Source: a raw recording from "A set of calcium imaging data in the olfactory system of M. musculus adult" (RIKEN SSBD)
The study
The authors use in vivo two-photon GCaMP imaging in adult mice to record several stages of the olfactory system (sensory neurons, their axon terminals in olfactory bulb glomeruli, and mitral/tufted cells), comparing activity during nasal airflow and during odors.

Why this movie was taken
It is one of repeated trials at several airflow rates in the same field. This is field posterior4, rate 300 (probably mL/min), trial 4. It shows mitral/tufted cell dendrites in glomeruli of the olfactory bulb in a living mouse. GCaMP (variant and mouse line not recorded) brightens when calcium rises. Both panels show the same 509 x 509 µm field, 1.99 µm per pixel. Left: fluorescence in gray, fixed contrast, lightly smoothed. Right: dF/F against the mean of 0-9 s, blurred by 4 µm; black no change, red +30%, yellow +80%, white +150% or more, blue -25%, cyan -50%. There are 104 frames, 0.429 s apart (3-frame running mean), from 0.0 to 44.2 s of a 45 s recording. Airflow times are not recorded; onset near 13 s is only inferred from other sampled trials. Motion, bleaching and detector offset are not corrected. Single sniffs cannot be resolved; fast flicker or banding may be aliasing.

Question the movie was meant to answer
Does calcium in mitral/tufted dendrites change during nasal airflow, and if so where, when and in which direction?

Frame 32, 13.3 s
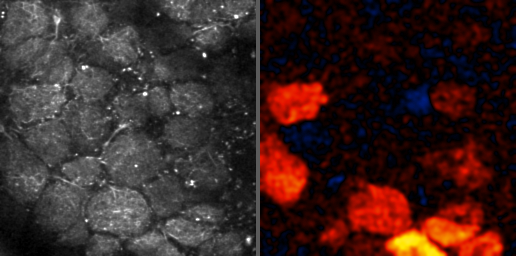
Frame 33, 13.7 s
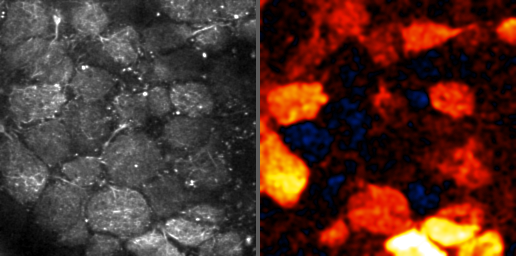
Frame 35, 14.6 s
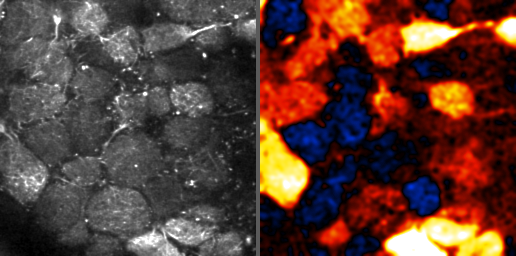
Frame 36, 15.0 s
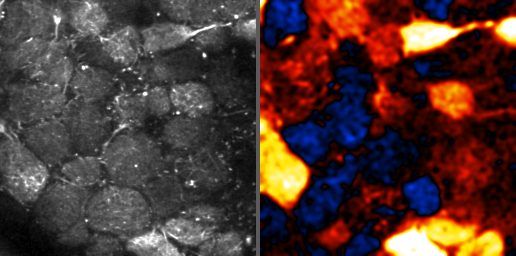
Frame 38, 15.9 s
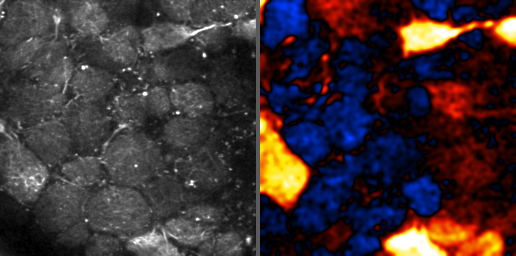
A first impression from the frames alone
The offset response looks like a partial sign-reversed copy of the onset response. Frames: several tufts excited only briefly at onset (large lower responder, small glomerulus's larger neighbour, glomerulus left of the triangular tuft) become more suppressed or stand out as the deepest suppressed glomeruli around 24-27 s. Over the same seconds the left-of-centre column and the large responder's lower-left neighbour, which fell during the probable airflow, rise above their means. The earlier notes treat the offset mainly as off-excitation, so the added suppression in onset-excited tufts is the new part. Inference: these glomeruli may signal change in flow, with interneurons or adapted receptors giving opposite-signed responses to increase and decrease. The match is only partial: an upper glomerulus is positive at both edges, and sustained responders simply switch off.

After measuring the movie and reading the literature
Airflow end: silenced spots rebound, excited ones lag
When airflow through a mouse's nose stops, bulb spots it had silenced from the start rebound within seconds, while five spots first excited and then silenced recover later and only one of them clearly dips further, so the apparent mirror image is mostly a difference between two groups.

What could not be tested comes first: cause. All six movies show one field, with no terminal, glutamate or interneuron imaging, so mechanisms below are inference.

Nasal airflow drives a repeatable sequence in mitral/tufted dendrites: a burst near 13 s, about 10 s in which most glomeruli fall below baseline while a few stay active, then recovery from near 23.5 s. The first reader proposed that the offset is a partial sign-reversed copy of the onset.

The statistical core holds in 6/6 movies. Without the four sustained responders, rho between onset and offset change is -0.62 to -0.76 at rate 300, -0.75 at 200 and -0.55 at 50, and -0.70 across trials. Blocks agree, in absolute fluorescence too.

The sign-reversed reading is not supported. The correlation mostly separates two classes: 83/83 onset-suppressed blocks rose at offset, while of 255 onset-excited blocks 85 fell and 103 rose. Within excited glomeruli at rate 300 the burst barely predicts the offset step (rho -0.16), though -0.40 at rate 50 leaves room for weak grading. Six of 12 excited ROIs do fall in all four rate-300 trials, in the reader's favour, but only one, the large lower glomerulus, falls at least 0.05 beyond its own earlier trend in all four. The small glomerulus's neighbour continues a decline, the one left of the tuft rises slightly, and the upper and left glomeruli are positive at both edges.

The excited ones look deepest blue at 24-27 s mainly because they recover late. Among ROIs suppressed during flow, 5 excited first half-recover at a median of 30.9 s and 10 not excited at 25.3 s (p=0.003), with the same direction in all six movies. The classes overlap, and the split was chosen after seeing the data.

The large lower glomerulus is more excited during slower flow, and its fall at offset grows with it (one trial each at 200 and 50). I infer that residual drive stops first and exposes a slower suppression. Its undershoot, clear at 300 but marginal at 200 and absent at 50, means some slow negative component exists; these movies cannot place it in interneurons or the periphery. The 1.3 s running mean blurs sub-second order but cannot create a 5 s class difference.

The nearest opened paper, PMC3578271, shows odor OFF responses and rebound after inhibition; mixed excited and suppressed neighbours are also known (PMC8059884, PMC11908152), as are airflow-sensitive mitral/tufted cells in rat (PMC3027679). What remains is the recovery difference by onset class, in one field. The probable source paper could not be read.

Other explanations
1. Opposite-signed coding of flow change (the reader's idea). For: negative rho in 6/6 movies; 6/12 excited ROIs fall in 4/4 rate-300 trials; the large lower one dips beyond trend. Against: 1/12 beyond trend by 0.05; little grading within excited ROIs at 300; 103 excited blocks rise versus 85 that fall; upper and left ones positive at both edges; ROI 195,226 falls at 300 but rises at offset at 200 (+0.06) and 50 (+0.22). About 10%.

2. New active lateral inhibition at offset onto the large lower glomerulus. For: its minimum is near 24.5 s as neighbours rebound, with undershoot. Against: the fall grows with its own lost excitation (one trial each at lower rates). Untested; about 12%.

3. Peripheral undershoot: sensory input falls below spontaneous level after strong drive. Untested, and compatible with the two-class account.

4. Artefact of motion, bleaching, display, averaging or division by baseline. Under 3% for the correlation: shifts at most 0.5 px, absolute F and cross-trial pairs agree, and neighbours move in opposite directions. The running mean (about 1.3 s) and slow indicator smear timing and prevent ordering events within about 1 s, but act alike on all ROIs and cannot make a 5 s class difference. Indicator decay after a burst could prolong brightness, not suppression.

5. Continued slow decline. Fits the small glomerulus's larger neighbour (residual about 0); not the large lower one.

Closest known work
Nearest: PMC3578271 (opened at passages), mouse juxtaglomerular neurons, odors. Same: OFF responses, inhibited cells resuming quickly at offset, rebound above prestimulus rate in 4/7; 91 glomerular regions 87% ON, 11% inhibited, 2% OFF. Differs: odor, mainly interneurons, no comparison of onset class with recovery. Left as new: for clean airflow in M/T dendrites, later recovery in 5 onset-excited than in 10 other suppressed ROIs, in one field.
PMC8059884 (opened at passages): M/T glutamate and calcium; transient, prolonged, suppressive and biphasic glomeruli; M/T calcium suppression nearly always accompanied by reduced glutamate. Differs: odor, not offset-focused in the passages read.
PMC11908152 (opened at passages): excited and suppressed M/T glomeruli in one field, non-monotonic with dose. Differs: odor; no offset pattern in the passages read.
PMC3027679 (opened at passages): rat M/T cells, clean airflow on versus off, 12 of 45 sensitive. Differs: single units, no offset map.
PMC8127944 (opened at passages): M/T glomeruli and plumes; adds 1 s after plume for rebound, leaves edges out of tracking analysis.
PMC13116878 (opened at passages): cites the probable source; no offset result in passages read.

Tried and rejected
Trend extrapolation removed the small glomerulus's neighbour as a true offset decrease. Splitting by onset class removed a graded reversal at rate 300, though rho within excited ROIs was -0.40 at rate 50. Motion, display and baseline-division causes were rejected by shifts, absolute F and cross-trial pairs. Sham steps did not reproduce the correlation at 300; one sham at rate 50 reached -0.37. The class difference in recovery was tested with two latency measures in all six movies. Not run: 200 trials 2-3 (five-movie limit), sensory-terminal or interneuron movies (none offered), other fields, raw data.

